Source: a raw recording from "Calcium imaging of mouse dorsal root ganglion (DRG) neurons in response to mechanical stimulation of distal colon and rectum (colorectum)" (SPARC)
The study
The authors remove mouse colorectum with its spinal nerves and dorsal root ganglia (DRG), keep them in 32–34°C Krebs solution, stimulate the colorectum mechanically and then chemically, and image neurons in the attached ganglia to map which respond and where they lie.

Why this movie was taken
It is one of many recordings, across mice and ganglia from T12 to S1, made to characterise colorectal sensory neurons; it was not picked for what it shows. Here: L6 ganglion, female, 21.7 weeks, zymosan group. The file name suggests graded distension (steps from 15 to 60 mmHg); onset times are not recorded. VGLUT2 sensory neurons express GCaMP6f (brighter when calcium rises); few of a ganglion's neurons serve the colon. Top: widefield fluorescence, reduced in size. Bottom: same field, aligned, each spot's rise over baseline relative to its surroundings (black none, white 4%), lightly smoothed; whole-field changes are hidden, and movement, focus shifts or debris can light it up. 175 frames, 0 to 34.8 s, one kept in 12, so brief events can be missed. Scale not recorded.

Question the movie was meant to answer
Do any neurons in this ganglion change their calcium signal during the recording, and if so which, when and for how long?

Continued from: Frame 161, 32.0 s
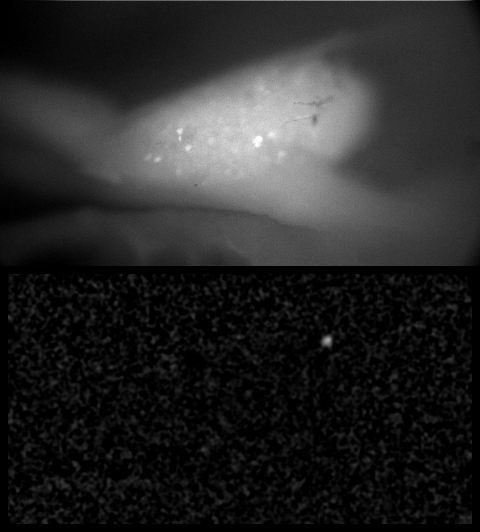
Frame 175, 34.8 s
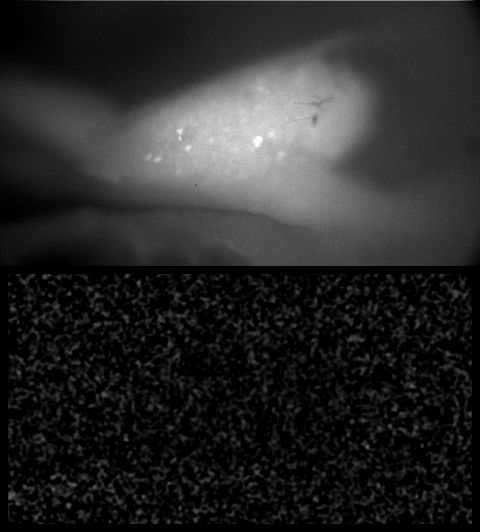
The second neuron has ended its last burst, and no neuron is firing detectably when the recording stops. Its calcium falls to a little over half by 32.4 s and is lost in noise by 33.0 s, so the episode begun around 31.2 s lasted under 2 s, as expected of a brief cluster of spikes followed by clearance. The coarser speckle at 34.8 s covers tissue and empty background alike, so it is not renewed activity.

Over the whole recording, four compact somata responded: the first mainly at 2.0–4.4 s, with brief returns near 6.3 and 8.6 s; the second from about 2.2 to 17.2 s and then in three short bursts; the third at 4.0–7.6 and 9.0–10.4 s; and the fourth from 14.6 to about 27 s. The deep, blurred candidates remain less certain. The bright somata never clearly joined in, so their brightness probably reflects expression or resting calcium. The ganglion's steps at 15.0–19.9 and 21.3–26.1 s fit two pressure steps. The fourth neuron's firing fits them roughly, but the second neuron's late bursts do not, so distension responses and spontaneous, perhaps zymosan-enhanced, firing may both be present.

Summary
Spikes from sensory endings in colorectum or other targets invade DRG somata and open voltage-gated calcium channels, so GCaMP6f brightens during firing and fades as calcium is cleared. This L6 ganglion was quiet at 0.0 s, then a few neurons fired with different time courses. The first was active mainly at 2.0–4.4 s, with brief returns near 6.3 and 8.6 s. The second, near the edge of the broad end, was raised from about 2.2 to 17.2 s, waxing and waning, then fired short bursts around 23.0, 26.6 and 32.0 s. Two mid-ganglion neurons, about five soma diameters apart, fired in different periods: the third at 4.0–7.6 and 9.0–10.4 s, with a flicker near 16.3 s, and the fourth from 14.6 to about 27 s. Broad, faint patches came and went, probably blurred deeper cells. No firing was detectable at 34.8 s.

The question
Yes. At least four compact, soma-sized sites changed their calcium signal, with episodes lasting from about 1 s to nearly 15 s. A patch toward the tapering end recurred, clearest at 22.4 s, but is not certainly one cell; others lay toward the rounded end. No stimulus record exists, yet the ganglion itself moves in steps, displaced at 15.0–19.9 s and further at 21.3–26.1 s. Two other distension recordings of this ganglion show the same pair of displacements, with the same spacing, whereas two shear recordings do not. They match the last two of four roughly 5 s pressure steps, as used in an earlier study of this kind (15, 30, 45 and 60 mmHg; PMC6513768). Smaller shifts near 2 and 8.5 s could be the first two. On that reading, the first neuron and the tapering patch fire near step onsets, so distension probably drove part of the activity. This is inference, and brief events may be missed.

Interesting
1. The fourth neuron is recruited late, fires through both large displacements and fades soon after the last. It behaves similarly in another distension recording, strongest around the third step, and is silent in a shear recording at this focus. It may be a higher-threshold muscular afferent. I am fairly confident of the timing, less of the class. Record pressure with imaging, randomise step order and trace colonic neurons retrogradely.

2. The second neuron's calcium waxed and waned for nearly 15 s, fell silent while the ganglion stayed displaced, then burst as it sprang back at 26.1 s and again at 31.2 s with no shift. Off-responses, intrinsic bursting or gut movement could cause this. The earlier study's bath contained nifedipine (PMC6513768), which should already damp contractions, but the bath here is not fully described. Repeat without distension, with gut movement filmed.

3. The tapering-end patch recurs at one fixed site and also responds in other recordings of this ganglion, more strongly at other focal settings. It is therefore very probably neuronal, though one cell or a cluster remains open. Two-photon imaging at depth, with a calcium-independent marker, would separate these.

